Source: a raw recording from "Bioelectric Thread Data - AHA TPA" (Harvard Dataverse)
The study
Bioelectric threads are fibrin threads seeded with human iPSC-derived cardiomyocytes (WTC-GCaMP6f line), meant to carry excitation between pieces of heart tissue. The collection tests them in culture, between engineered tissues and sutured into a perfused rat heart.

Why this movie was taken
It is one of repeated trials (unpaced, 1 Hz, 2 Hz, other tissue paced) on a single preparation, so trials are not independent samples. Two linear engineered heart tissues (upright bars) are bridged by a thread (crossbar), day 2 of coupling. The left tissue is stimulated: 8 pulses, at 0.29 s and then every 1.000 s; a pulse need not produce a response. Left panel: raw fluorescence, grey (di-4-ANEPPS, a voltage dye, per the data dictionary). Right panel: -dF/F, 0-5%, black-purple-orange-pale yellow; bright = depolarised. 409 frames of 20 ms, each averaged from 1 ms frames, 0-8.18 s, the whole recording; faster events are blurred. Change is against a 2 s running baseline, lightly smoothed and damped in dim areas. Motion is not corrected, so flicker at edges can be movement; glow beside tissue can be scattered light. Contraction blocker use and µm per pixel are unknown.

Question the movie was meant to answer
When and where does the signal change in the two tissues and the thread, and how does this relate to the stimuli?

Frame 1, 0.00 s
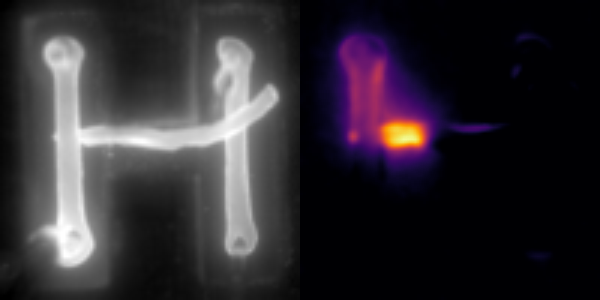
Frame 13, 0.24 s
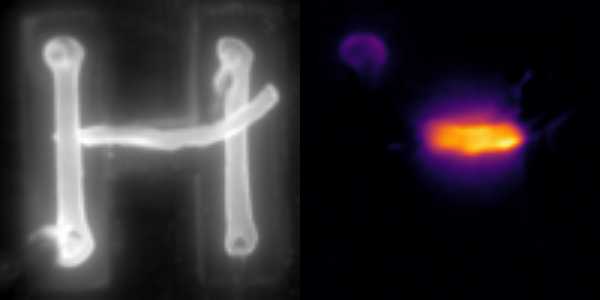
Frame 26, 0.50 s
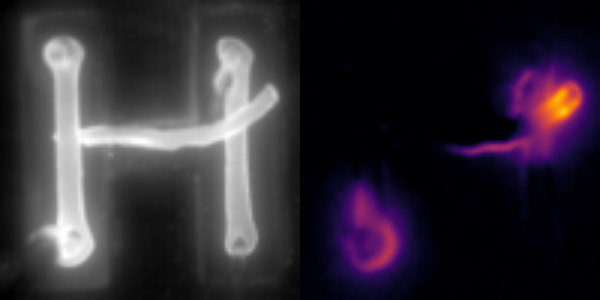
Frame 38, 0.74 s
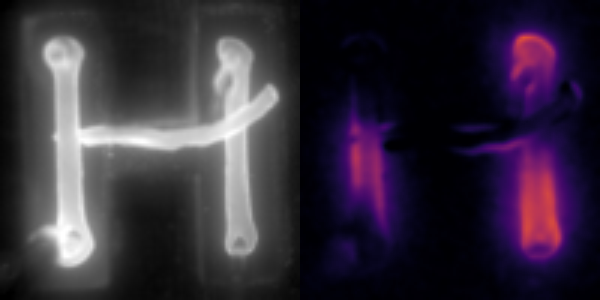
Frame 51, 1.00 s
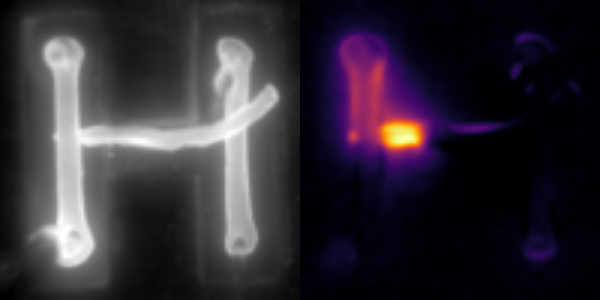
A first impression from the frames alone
A large tissue takes about 0.2 s to excite a thin thread, although the load looks easy. The left wave reaches the joint by about 0.7 s, but the thread's first segment is still dark at 0.74 s and just firing at 0.92 s. The same hold is seen at 1.86, 2.79 and 5.83 s, before entry at 3.97 and 7.00 s. A big source driving a thin strand should normally face little load, so the delay points to high joint resistance or a weakened source. From my earlier notes on sister trials, the delay shortens after long pauses and most beats fail at a faster rate. That makes the entry joint, not the thread, the likely safety limit. The cause is a guess: sparse gap junctions, an unexcitable fibrin gap, or incomplete recovery.

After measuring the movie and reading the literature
Excitation waits 0.2 s entering the thread
In one preparation beating once per second, the electrical wave passed the joint in the left heart tissue on time but the attached thread fired about 0.2 s later in 24 of 24 beats, and this wait was shorter after rest and turned into frequent failure at a faster beat; the cause was not tested.

Untested first: no drug, stain, later day or 1 ms frames were available, all movies come from one preparation, and a search for a below-threshold thread response during blocked waves found none above glow. What follows is timing; the mechanism is inference.

The timing holds. At 1 Hz the wave climbs the left tissue at about 86 px/s, passes the thread joint and continues without measurable slowing. The thread edge fires 181-211 ms later in 24 of 24 beats across three trials. Joint pixels rise twice, about 420-440 and 620 ms after the stimulus: surface tissue is on time and the thread is late. The same extrapolation over a mid-thread gap gives about -8 ms. A synthetic joint with no delay, averaged to 20 ms, gives at most 5.5 ms, so averaging or projection of timing does not create it. Projection does hide deep cells, and up to 40 ms may be tissue travel to the thread's upper edge.

The wait is not fixed. In the unpaced trial, bottom waves take 82-91 ms after about 3 s and 174-189 ms after about 1 s, but four top waves take only 24-35 ms. Thus just 2 of 8 unpaced beats show about 0.2 s. In the 2 Hz trial the tissue cycles at about 0.62 s; 2 of 12 assessable waves enter, after about 280-340 ms by three readings. Two of the ten failures are read under thread glow.

The reader's rate claim and entry-block claim are supported here. "The entry joint, not the thread, is the safety limit" holds for the one 2 Hz trial only; the exit joint was never challenged at that rate. The "easy load" paradox is weaker than stated: exit costs 174-204 ms in 21 of 21 measurable beats, and the rotated trial shows steps at both joints too. But the directions are not equal at joint 1 (about 190 in, about 145 out), exit is less rate-sensitive (115-170 ms elsewhere), and top waves enter quickly. These count against a simple symmetric resistor.

I favour weak contact plus a weakened source (0.5). At 2 Hz the tissue upstroke is slower, its amplitude dips at the joint and it travels more slowly. One thread beat after 3.1 s of rest was still 312-320 ms late, so visible thread recovery is not enough. Late hidden cells in the overlap remain a serious rival (0.25).

The record reports successful propagation only. Fused spheroids with a fibroblast segment already show a 102 ms step, double upstrokes and block; the AV node shows rate-dependent steps. What is left is a measured example at a fibrin-thread joint: a new case of a known kind.

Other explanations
1. Hidden late cells in the overlap (deep tissue or buried thread). For: overlap and two-dimensional imaging; no electrotonic foot seen. Against: surface tissue on time; stub and right edge fire within about 20 ms. Not excluded, probability 0.25.
2. Contact geometry, entry at the upper or upper-right edge. For: top waves 24-35 ms against bottom waves 82-91 ms. Against: 3-4 px of offset explains about 40 ms, not 190 or 300 ms. Contributor; 0.1 as main cause.
3. Unrecovered thread or junction cells. For: rate dependence and block. Against: 312-320 ms after 3.1 s of visible thread rest (n=1). Hidden junction cells could still be refractory. 0.1.
4. Pure source-sink mismatch. Against: thick-to-thin should be easy, and both directions show steps. Below 0.05.
5. Optical or averaging artefact. Against: raw and processed panels agree, mid-thread control about -8 ms, synthetic control at most 5.5 ms, delay varies roughly tenfold. Below 0.03.

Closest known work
Nearest: PMC5929561 (opened). Optical mapping of fused cardiac spheroids; a fibroblast spheroid between myocyte spheroids gives a step delay of 102.2 +/- 27.4 ms (5.9 ms for a myocyte spheroid), double upstrokes, and block in 9 of 35. Same: step delay and two-step signal at an engineered interface. Differs: deliberate fibroblast volume, hours after fusion, no thread. Left as new: the size of the step, its change with rate and direction, and the block at a fibrin-thread joint.
PMC12740972 (opened): cell pairs; delay rises with junctional resistance, then fails. Same principle, cell scale.
PMC10154624 (opened): atrium to AV node step grows from 26 to 89 ms before block. Same rate pattern, native tissue.
PMC12477673 (opened): mini engineered tissues in rabbit heart, coupling delay 89 +/- 50 ms, 2:1 to 4:1, no evidence of gap junctions, field effect modelled. Similar delay and ratios; calcium, acute graft.
PMC6004416 (opened): fibrin microthreads with iPSC cardiomyocytes, conduction along the thread only.
PMC10528042 (not opened; abstract): cell-laden fibrin fibres proposed for AV block.

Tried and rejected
- 50%-crossing times on joint pixels: thread glow merges with tissue and shifts them.
- 2 Hz arrivals: my first fit gave 316 and 312 ms; a below-only chained fit gives 283 and 320 ms; direct joint readings give about 330-340 ms. The range 280-340 ms replaces the single value.
- 2 Hz wave count: the first fit listed one wave twice (2.332 and 2.346 s). The chained fit finds 12, missing the one near 2.34 s and misplacing one near 5.3 s (168 px/s), both under thread glow. I count 13, the last too late to assess, hence 12; two of the ten failures are read under glow.
- I had called the slow 2 Hz tissue speed a fitting bias; clean fits repeat it, so I withdraw that.
- The two conducted 2 Hz waves followed slightly longer intervals (10-20 ms): within error, not claimed.
- No subthreshold foot above glow.
- Upstroke slopes differ in frame time between movies (20 and 30 ms) and rise with top waves, so rate and direction are confounded.
- Main-movie x=22 above-joint fits scatter from 172 to 336 ms with the wider site set because glow is picked up; not used.

